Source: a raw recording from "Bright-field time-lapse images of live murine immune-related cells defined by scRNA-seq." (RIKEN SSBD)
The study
The depositors filmed single live mouse cells in bright field, then isolated each with an automated cell picker and assigned its type by single-cell RNA sequencing. One set covers three cell lines (T cell, leukemia, hematopoietic progenitor); the other covers primary blood CD4+ T, CD8+ T and B cells.

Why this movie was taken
It is one of many recordings in a collection pairing label-free movies with sequencing-defined cell types; it was not chosen for a particular event and may be uneventful. This cell was typed as the hematopoietic progenitor line; the three lines were apparently imaged as a mixture (inferred from the file name). Greyscale transmitted light, 20x objective, one focal plane; brightness is optical contrast and depends on focus, not a reporter. 30 frames, 1 min apart, 0 to 29 min. The field is 32 x 32 µm, enlarged 4x to 0.08 µm per pixel, with fixed contrast and no frame averaging. The crop appears re-centred on the cell in each frame (inferred), so travel cannot be measured. No treatment is recorded; medium, temperature and substrate are unknown.

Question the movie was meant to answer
What do the outline, size, surface and internal texture of this cell look like over 29 min, and do they change?

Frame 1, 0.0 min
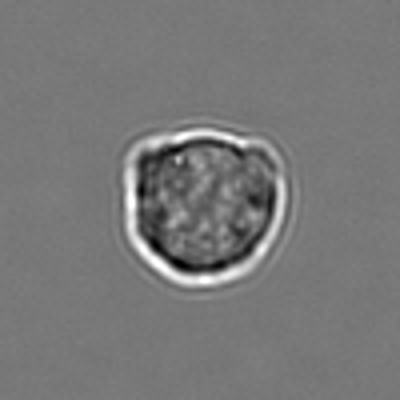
A hematopoietic progenitor is a non-adherent blood-forming cell, typically with a large nucleus and a modest rim of cytoplasm holding mitochondria, vesicles and ribosomes. Beneath its plasma membrane, a cortex of actin and myosin pulls the surface toward a sphere. Where the cortex weakens or detaches, cytoplasmic pressure can push out a bleb, and where actin polymerises, the membrane can ruffle or protrude. The recording asks how active that surface is, and whether size and internal texture hold steady, in a cell whose identity comes from sequencing rather than from a label.

The cell is now intact, about 12 µm across, and isolated, with a continuous, sharply refracting border that suggests an unbroken membrane. It is not a resting sphere: one side is smoothly rounded, but the opposite side carries two broad shoulders flanking a shallow arc. The shoulder with the thinner, fainter border is probably a low bleb or a ruffle; a single frame cannot tell which, or whether it is growing or retracting. The interior is finely mottled, with one small, highly refractile granule near the other shoulder, probably a vesicle or lipid droplet. The nuclear boundary cannot be traced with confidence, and no cleavage furrow or fragmentation is visible.

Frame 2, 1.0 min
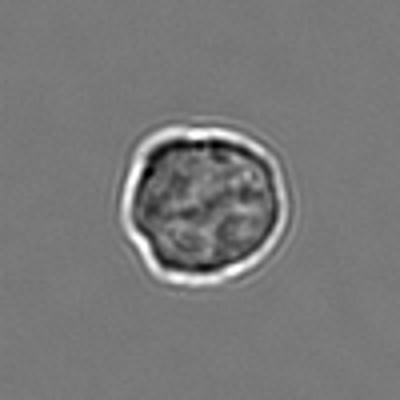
The progenitor shows a different outline after a minute, and it has also been carried about 16 µm, more than its own diameter, across the fixed background pattern. A dish-bound cell on a sliding dish could do that, but so could a loose cell drifting in the medium, so this change mixes true reshaping with whatever turning went with the travel. Both shoulders have flattened into a more even curve, including the thin-bordered one, while a shallow concavity has appeared on the opposite, previously smooth flank. Overall size stays close to 12-13 µm and the border is unbroken, so nothing suggests swelling or leaking. A plausible mechanism is that actomyosin pulled the low protrusions back in while cortical tension shifted elsewhere; the loss of the thin-bordered shoulder fits a retracted bleb or ruffle, without telling which.

The interior has also been rearranged, from fine mottling to coarser dark patches and curved bands, and the refractile granule cannot be matched securely to the fainter spots now near the other side. Another progenitor of this set that stayed in place kept its internal pattern recognisable from minute to minute while its edge still changed, so rolling or a focus shift is the likelier source of the new texture here, and reshaping of the surface remains credible.

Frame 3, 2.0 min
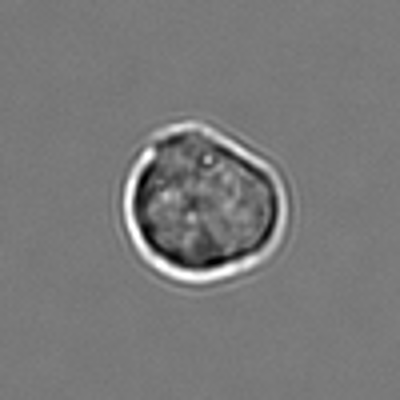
The progenitor is pushing out a new low bulge while smoothing the flank that was dented a minute ago, so neither feature is a fixed part of its shape. The bulge has a thin, faint border that meets the thicker border of the cell body at an abrupt step, and its interior looks fairly even. That favours a bleb, where membrane lifts from a weakened or detached actin cortex and cytoplasm flows in, although an actin-driven ruffle remains possible. On its other side the surface has flattened into a nearly straight flank, perhaps under local cortical tension. Width is still about 12-13 µm, with no sign of swelling or rupture.

The coarse dark bands have given way to finer mottling, with one sharp granule near the base of the bulge and another near the centre. Either could be the granule seen at the start, but neither can be matched securely. Such a complete change of texture in a minute suggests that rolling or a focus shift contributes alongside true surface remodelling.

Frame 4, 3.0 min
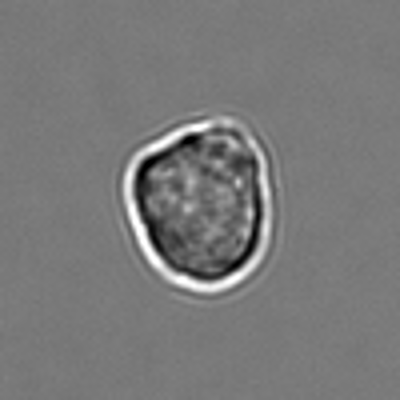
The progenitor has elongated while its bulge has shifted around the edge, roughly a sixth of a turn. The outline, about as long as wide a minute ago, is now nearer 14 by 12 µm, so the cell is being drawn out rather than clearly growing. The thin-bordered bulge, the granule near it and a fairly straight flank keep a similar order but lie further round, which suggests the cell turned partly in the image plane and carried them along. A bleb can also travel round a cell as its cortex detaches ahead and reattaches behind, or one can retract beside a new one; frames a minute apart cannot exclude either.

Turning alone does not explain the elongation or the newly flattened flank on the other side of the bulge, so the cortex is probably also contracting unevenly. The bulge now contains mottling and a curved line parallel to its edge, possibly reforming cortex or simply an optical fringe. The border remains unbroken.

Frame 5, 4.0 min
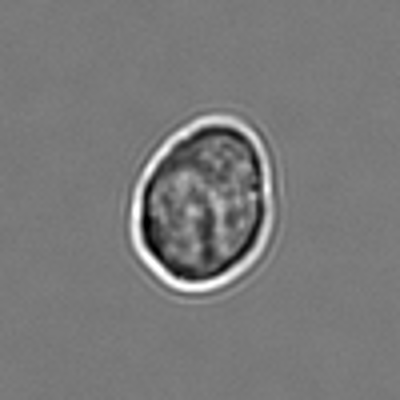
The progenitor has absorbed its bulge into a smooth, egg-shaped outline without losing its elongation, still about 14 µm long but now roughly 11 µm wide. The bulge's end of the cell reaches about as far as before, yet its thin border now matches the rest of the edge and the step at its base is nearly gone. That suggests the bleb was stabilised rather than fully pulled back. In other blebbing cells, blebs grow over tens of seconds, the actomyosin cortex reforms beneath the membrane towards the end of expansion, and some large blebs do not retract (PMC9337749). Here, a change in edge steepness or focus could also thicken the border, especially in a cell that may be rolling.

The neighbouring shoulder has flattened too, so tension is probably more even around the cell. Two granules, one central and one near the edge, lie close to their previous positions and are plausibly the same pair, which argues against a large roll this time. A dark band has appeared between them and the broader end, perhaps a nuclear fold or simply a different optical section.

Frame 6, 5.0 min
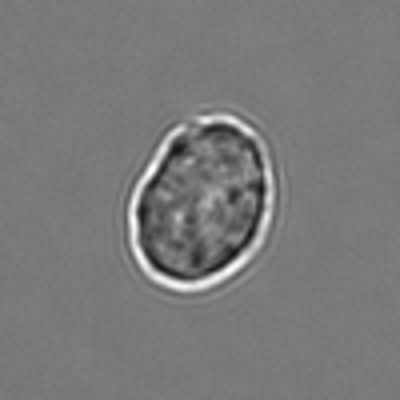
The progenitor is holding its overall form while remodelling one shoulder at the narrower end, where the bulge had been absorbed. It is still about 14 by 11 µm, but the flank running from that shoulder toward the broader end has gone from gently convex to slightly hollow, probably through local cortical contraction. At the shoulder the bright border is now interrupted for about 1 µm. A tear is unlikely, because the cell has neither collapsed nor visibly lost contents; a small fold, the start of a bleb or ruffle, or a granule against the membrane could each cancel the edge contrast there. So the cortex at this end may not have settled as fully as the smooth outline a minute ago suggested.

Inside, the long dark band has broken into separate patches, which weakens the idea of a persistent nuclear fold. A granule near the centre plausibly persists, slightly displaced, whereas the one at the edge is no longer distinct. That fits modest internal movement or a focus change better than a large roll.

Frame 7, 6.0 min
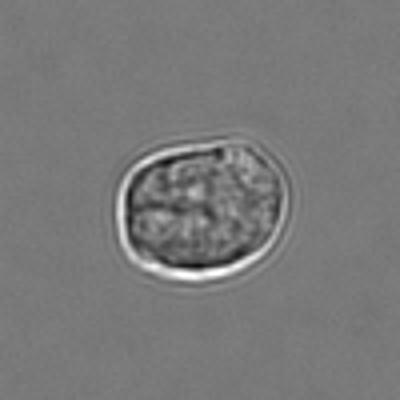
The progenitor has turned and is now raising a broad, low bulge from the shoulder where its border was interrupted. Its long axis has swung by roughly 60 degrees, while its size remains about 14 by 11 µm. The flattened flank and the dark spot at its end have kept their order beside the narrower end, which favours a turn over coincidental shortening and lengthening. The landmarks have not all shifted by the same angle, so the cell probably deformed as it turned.

From the dark spot onward, a thin, faint border now wraps around much of the narrower end, meeting the thicker edge at a step. This supports the earlier suggestion of a starting bleb or ruffle over a lone granule at the membrane, and suggests that cortical weakness has spread there. Mottling extends close to the bulge's edge, so cytoplasm has probably entered it; tilt could also thin the border. The hollow flank has nearly straightened, perhaps as local tension eased.

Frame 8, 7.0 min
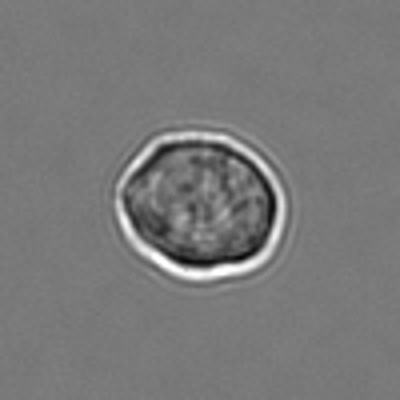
The progenitor has lost its thin-bordered bulge within a minute and drawn its edge into several flatter faces, so any cortical weakness there was short-lived or has moved out of view. A thick border now runs around the formerly bulging end, and neither the step nor the dark spot beside it remains. Because that end reaches almost as far as before, a rebuilt cortex beneath the bleb fits better than full retraction, although a roll or focus change could also thicken the edge.

The opposite end has narrowed to a blunt corner beside a newly straight flank, and a shallow dent has formed along another side, probably from uneven actomyosin tension. The cell is slightly rounder, about 13.5 by 12 µm, without clear swelling or leakage. Inside, the dark band and bright central granule have given way to curved streaks and scattered patches. One pale arc lies near the narrowed end, but it is too incomplete to call a nuclear boundary. This wholesale change makes some rolling likely alongside real deformation.

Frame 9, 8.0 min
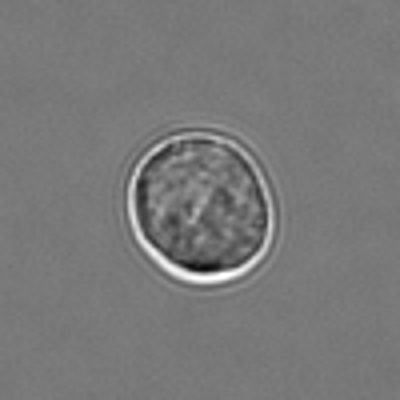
The progenitor has rounded up, losing the blunt corner, straight faces and shallow dent within a minute, so those were transient deformations rather than fixed structures. It now measures about 12.5 by 11.5 µm, with only gently flattened flanks, which suggests that cortical tension has become more even and is pulling the surface back toward a sphere. The outlined area is roughly a tenth smaller, but that need not mean lost volume: a cell that rounds up can grow taller, and an elongated cell viewed closer to end-on would also look smaller and rounder.

The border has thinned around much of the cell while staying thick along one side. With no clear step or bulge, this is probably a change in tilt or focus rather than widespread blebbing. Inside, the curved streaks and pale arc have given way to finer mottling, with a pale streak about 3 µm long near the centre. It could be a nuclear fold or an organelle, but nothing earlier matches it, so some rolling remains likely.

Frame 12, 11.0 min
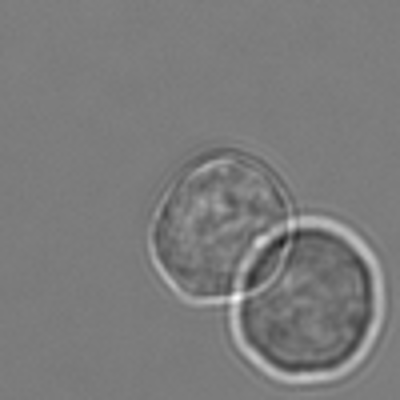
The progenitor is no longer alone: another rounded cell, about 12 µm across, has come alongside and now lies partly over or under it. The newcomer first emerged as a faint ring, then gained contrast as the centre-to-centre distance fell from roughly 12 to 9 µm, so it probably drifted or settled in from another height; its type is unknown. Both outlines continue through the overlap, which argues against fusion or engulfment and favours two cells at different levels. Whether their membranes touch cannot be judged.

The progenitor kept reshaping meanwhile. A small notch beside a shoulder came and went, and two flattened flanks now meet at a blunt corner, probably through continuing uneven cortical tension. Its border has thinned and, opposite the neighbour, doubled into a bright inner line and dark outer band. A change in height or tilt explains this better than a bleb, perhaps because the neighbour nudged it. One highly refractile granule appeared near that edge, then was lost, consistent with rolling or defocus.

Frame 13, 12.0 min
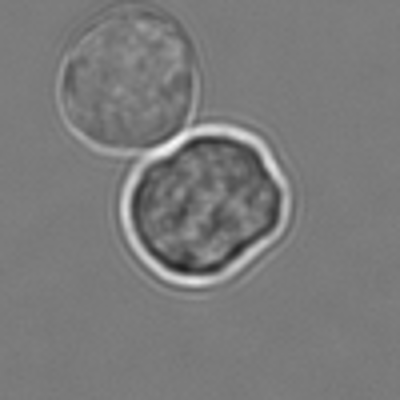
The two cells have slid apart, from overlapping to meeting only at their edges, with their centres now about 11 µm apart instead of 9. Both outlines survive whole, so they had not fused and neither had engulfed the other. Moving several micrometres past each other within a minute also means they cannot both be held fast to the dish. The centred cell is probably now the newcomer: the thick-bordered cell keeps its position relative to the thin-bordered one, which still carries the doubled edge on its far side. The crop most likely switched cells, so the cell followed until now would be the off-centre one. Cells were picked for sequencing after imaging, so the progenitor label could belong to either; nothing in the image settles which.

The newcomer has deformed from nearly round to lobed, about 13 by 12.5 µm, with a shallow dent facing its neighbour and others on free flanks. Contact could press in the first, but the others suggest uneven cortical contraction, much as the first cell showed earlier. That first cell has become smoother, losing its blunt corner, perhaps as tension evened out or as it rolled.

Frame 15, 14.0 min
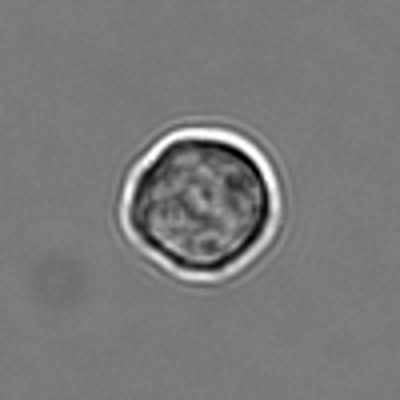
The centred cell goes on deforming with no other cell in view, so its dents do not require a neighbour pressing on it. The neighbour first came back across it: at 13 min a faint ring, probably the same cell now far out of focus and therefore at another height, overlapped much of its outline, and by 14 min the ring was gone. The cells thus met edge to edge only briefly between two overlaps, as expected of loose cells passing over one another. The diffuse smudge nearby at 14 min is only about 5 µm across, too small for a cell of this size, and is more likely debris or a mark out of focus. Because the crop probably switched cells earlier, the centred cell cannot be identified securely as the one first followed.

The lobed outline first smoothed into an egg, about 13.5 by 11.5 µm with one flank notch, then shortened to roughly 12.5 by 12 µm, with straighter sides and a shallow dent where the surface had been smooth. Uneven cortical actomyosin tension fits best, though rolling probably contributes, since the cell was carried about 25 µm between 13 and 14 min. The smaller outline and stronger edge contrast may mean a taller cell or a focus shift rather than lost volume. Curved dark bands replaced the pale interior patches, but no nuclear boundary is clear.

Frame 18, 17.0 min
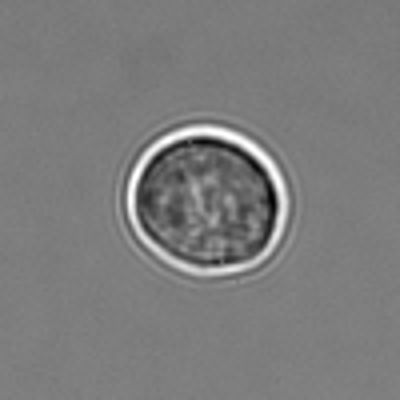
The centred cell has smoothed itself into an oval after passing through two short-lived deformations, with no other cell in view. It is also being carried 23-27 µm across the fixed background pattern each minute, in the same general direction as the first cell before the encounter. A shared direction points to moving medium or a moving dish rather than crawling by either cell. By 15 min it had narrowed to about 13 by 12 µm, its earlier dents had largely evened out, and the border thinned and stepped over about 1 µm on one flank, perhaps a small bleb, ruffle or fold. A minute later no such step remained, and the surface came to a blunt corner between two straighter flanks, as uneven cortical tension could produce. That corner has now rounded off, probably as tension evened out or as the cell turned, leaving only gentle flattening. Size is nearly unchanged and the border is continuous, which argues against swelling or rupture.

A pale patch beside the centre at 15 min plausibly persisted as a brighter streak at 16 min, so the cell may have rolled little in that minute. The narrow, differently oriented streaks seen now cannot be matched to it, so the latest rounding could include a roll or focus shift.

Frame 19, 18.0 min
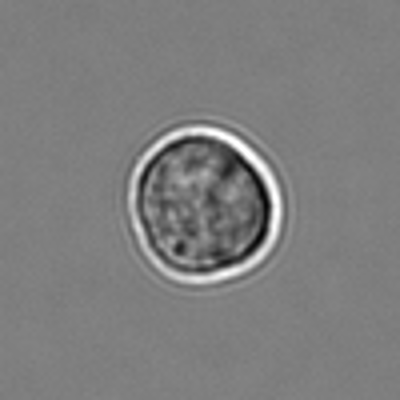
The centred cell has left its smooth oval within a minute, so the even outline at 17 min did not last. The flank that had been gently flattened now swells into a rounded lobe, while the two sides flanking the blunt shoulder opposite have become straighter and slightly hollow. The lobe's border is continuous, without a thin-edged step, so broad cortical deformation fits better than a fresh bleb: actomyosin probably tightens along the hollow flanks and displaces cytoplasm into the lobe. The cell still measures about 12.7 by 12 µm, so contents shifted without evident swelling or loss.

Its long axis has also swung, and the cell was carried about 26 µm in that minute. Turning the earlier outline by roughly 50 degrees removes nearly half of the mismatch, so part of this change may be a turn rather than new contraction. The pale streaks have gone, and a compact dark spot about 1 µm across has appeared inside the lobe, perhaps a granule or vesicle brought into this optical section. With no earlier match for it, rolling or a focus shift probably contributes.

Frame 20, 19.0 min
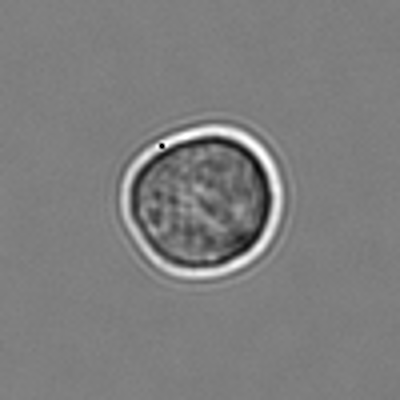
The centred cell has drawn out a different side, replacing the lobe it had a minute ago, so that lobe was another short-lived deformation. A blunt shoulder now stands between two flattened flanks on the side opposite the earlier one, where the surface has become smoothly convex. Cortical tension has probably eased there and tightened along the newly flattened sides, although a roll or large turn could have carried some shape round. The long axis has swung again, yet the cell remains about 13 by 12 µm with a continuous border, which fits redistributed contents rather than swelling or loss. No thin-bordered bleb is evident.

The compact dark spot is no longer distinct, and a pale streak about 3 µm long has appeared near the centre, perhaps a nuclear fold or an organelle; neither can be matched securely across the minute. The tiny black dot on the border is roughly one original pixel, probably a pixel artefact rather than a granule or a break in the membrane.

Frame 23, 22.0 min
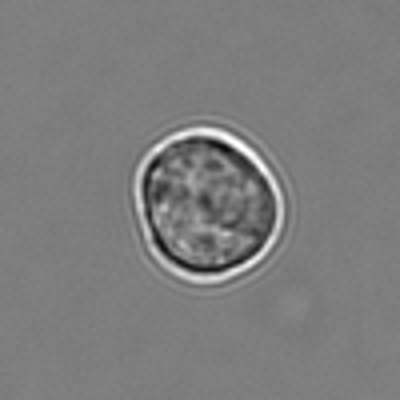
The centred cell is still working its surface unevenly, and one blunt corner may have lasted longer than most of its earlier deformations. At 20 min a shallow notch indented one flank; it had largely evened out by 21 min, when a corner stood out elsewhere between a convex side and a flattened one. By 22 min a broader, thin-bordered shoulder occupies nearly the same place, next to a newly straight flank. This may be the same protrusion widening as cortical tension falls there and rises along the straight side, but a roll could have brought a similar contour into view. There is no abrupt step to establish a bleb.

The cell stays about 12-12.5 µm across with an unbroken border, so neither swelling nor rupture is evident. A highly refractile granule, probably a vesicle or lipid droplet, was sharp only at 20 min, and the internal texture changed every minute, so rolling or defocus probably contributes.

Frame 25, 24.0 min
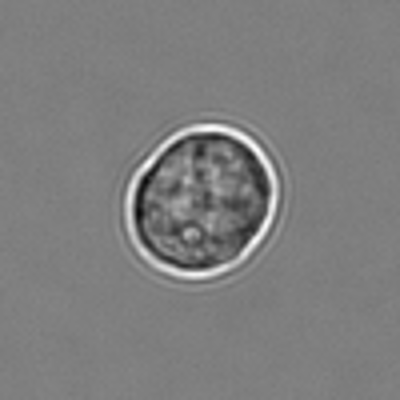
The centred cell has moved its flattening to two opposite flanks, so uneven tension is now narrowing it across the middle. At 23 min the formerly straight flank had bulged outward, while a small notch and a hollow side appeared elsewhere. Both features roughly hold at 24 min and leave a cell about 12.5 by 10.5-11 µm, with an unbroken border. The paired flattening is too shallow to call a cleavage furrow. The persistent shoulder had become a sharper corner at 23 min, then blended into the rounded side, so it probably lasted 2-3 minutes.

A round, highly refractile body about 1 µm across appeared near the edge at 23 min. A similar body, now ringed by a dark fringe, lies about 3.5 µm away and farther from the membrane, and is plausibly the same vesicle or lipid droplet. The flanks did not turn with it, which argues against a simple in-plane turn and favours internal movement, or rolling with reshaping. The wider texture changed too, so neither is settled.

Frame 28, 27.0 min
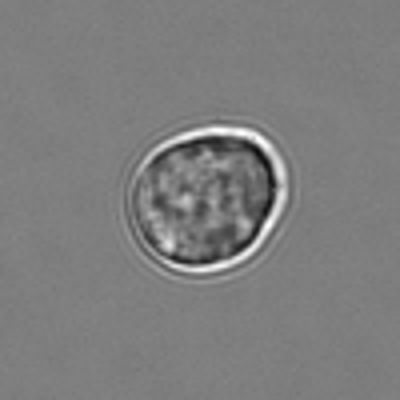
The centred cell has released its narrowed middle without deepening it, which supports the earlier reading of uneven cortical tension rather than a cleavage furrow. By 25 min one waist flank had rounded out while a neighbouring side flattened. The cell was rounder at 26 min, then lengthened to about 13 by 11.5 µm, with blunt corners and a straight flank toward one end, probably as actomyosin tension shifted again. Its travel slowed as well, from about 18 µm a minute up to 26 min to about 5 µm in the last minute, yet shape and texture went on changing, so the changes do not simply follow how fast it is carried.

The opposite end has stayed smoothly rounded while its border faded over the last two minutes. A broad bleb could thin the edge, but the gradual transition without a step, and the thick border across the cell, fit tilt or a height difference better.

The ringed vesicle or droplet disappeared by 25 min, perhaps by leaving the focal plane. A pale patch near the thin-bordered end plausibly persists from 26 to 27 min, although a dark curved band beside it has broken up. Internal movement or partial rolling therefore probably accompanies the reshaping, with no evident swelling or rupture.

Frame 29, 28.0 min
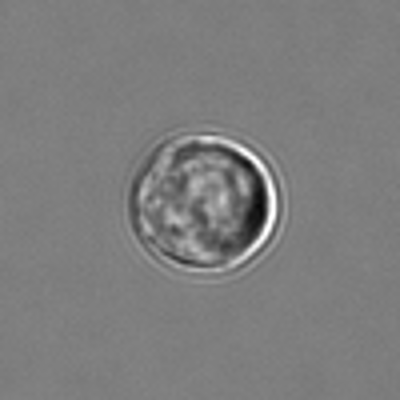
The centred cell has rounded up again, pulling in its blunt corners until it measures about 11.5 by 11 µm, as more even cortical tension would do. Its outlined area is roughly 12% smaller than a minute ago, but the cell has probably grown taller or turned closer to end-on rather than lost volume, since the border shows no rupture and no contents have visibly escaped. It was carried only about 4 µm in this minute, so the contraction was not accompanied by fast drift.

The rounding is not complete. One flank of the thin-bordered side has flattened and turned slightly hollow, and the border there has broadened into a pale, diffuse band that meets the thicker edge at a small step. This could be a membrane fold, a ruffle or a low bleb. The thin border along the rest of that side, opposite a bright edge backed by a broad dark crescent, adds support for tilt or a height difference.

Pale curved streaks now lie near the centre and the earlier pale patch cannot be matched securely, so rolling probably accompanied the contraction. No nuclear boundary is clear.

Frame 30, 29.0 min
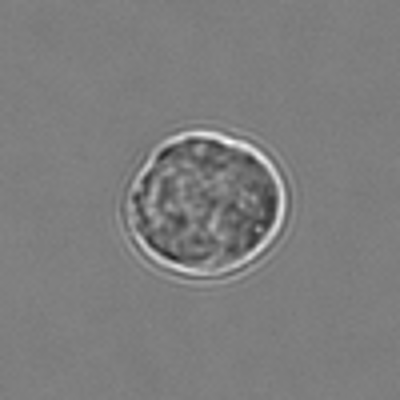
The centred cell has spread back out to about 12.4 by 11.3 µm, regaining roughly a tenth of its outlined area. So quick a rebound supports the earlier reading that rounding changed its height or tilt rather than its volume. The border is now more evenly thick and the dark crescent has gone, which fits a more level or better-focused cell. It is also being carried faster again, about 13 µm in this minute, so a turn is plausible.

The hollow flank plausibly persists as a shallow dent, with a second one further round; between them the surface bulges into a low, thick-bordered shoulder, probably from uneven cortical tension. The diffuse band there has sharpened into ordinary edge. Below the first dent, though, the border stays thin and patchy for 3-4 µm, perhaps a low bleb or ruffle, or residual tilt.

Finer mottling and a newly visible refractile granule near the opposite edge suggest some rolling or refocusing. The recording ends with the cell intact and still reshaping, without division or rupture. It is probably not the cell followed at the start, and because picking came after imaging it may be this cell, rather than the first, that was sequenced as a progenitor.

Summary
A suspended blood-forming cell balances cytoplasmic pressure against the tension of an actomyosin cortex; where tension is uneven, the surface can flatten, dent or bulge. The first cell began with two shoulders (0 min) and lost them within a minute. It showed a thin-bordered, bleb-like bulge at 2-3 min, which had blended into an egg-shaped outline about 14 by 11 µm by 4-5 min. A second bulge at 6 min was gone by 7 min, and the cell rounded up at 8 min. Throughout, the followed cell was carried across the fixed background pattern, typically 12-29 µm a minute in one general direction, slowing to 4-5 µm a minute only at 26-28 min.

A second cell overlapped the first by 11 min, lay edge to edge with it at 12 min, both outlines intact, and a faint ring overlapped the centred cell again at 13 min before leaving view. The crop probably switched to the newcomer at 12 min. Cells were picked after imaging, so the progenitor label could belong to either cell. The centred cell kept forming lobes, corners and flat flanks, narrowed across the middle at 24 min, rounded up at 28 min and spread again at 29 min. Neither division nor rupture was visible.

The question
The movie answers it partly. Outline and surface clearly change, often within a minute: shouldered at 0 min, egg-shaped at 5 min, lobed at 12 min, nearly round at 19 min and shallowly dented at 29 min. Some of that may be a lumpy cell seen from new sides as it turns. Size stays roughly 11-14 µm across without clear sustained growth or shrinkage, but volume cannot be measured from one plane. Texture is mottled with occasional granules and changes nearly every minute; rolling and focus prevent reading this as purely internal rearrangement, and no nuclear boundary is clear. The account is one cell's for 0-11 min and probably another's from 12 min, so it is not a continuous 29-min record of one identified progenitor.

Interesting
1. The followed cell travelled at least 460 µm over the 25 one-minute steps that could be measured, in much the same direction before and after the probable switch. Moving medium or a moving dish fits better than crawling. Its internal pattern was hardly recognisable from minute to minute, whereas a progenitor from another plate that stayed in place kept its pattern while its edge still changed by a similar amount. This suggests that much of the texture change here is rolling or refocusing, while surface reshaping can be real. Confidence is high for the travel relative to the background, low for its cause. Whole-field images with dish-fixed beads would separate stage, flow and cell motion.

2. The two cells overlapped, met edge to edge, probably overlapped again and then parted, with dents on free flanks as well as the facing one. This suggests weak or absent adhesion and reshaping that needs no contact. That they slid past each other is fairly certain; membrane contact, and which cell was sequenced, are not. Uncropped z-stacks with each cell dyed differently would settle contact and identity.

3. Outlined area fell about 12% at 28 min and largely recovered at 29 min. Cortical contraction may have made the cell taller, or it may have tilted; true volume change seems less likely. Confidence is moderate for the area change and low for its cause. Fast three-dimensional membrane imaging would measure volume and orientation directly.

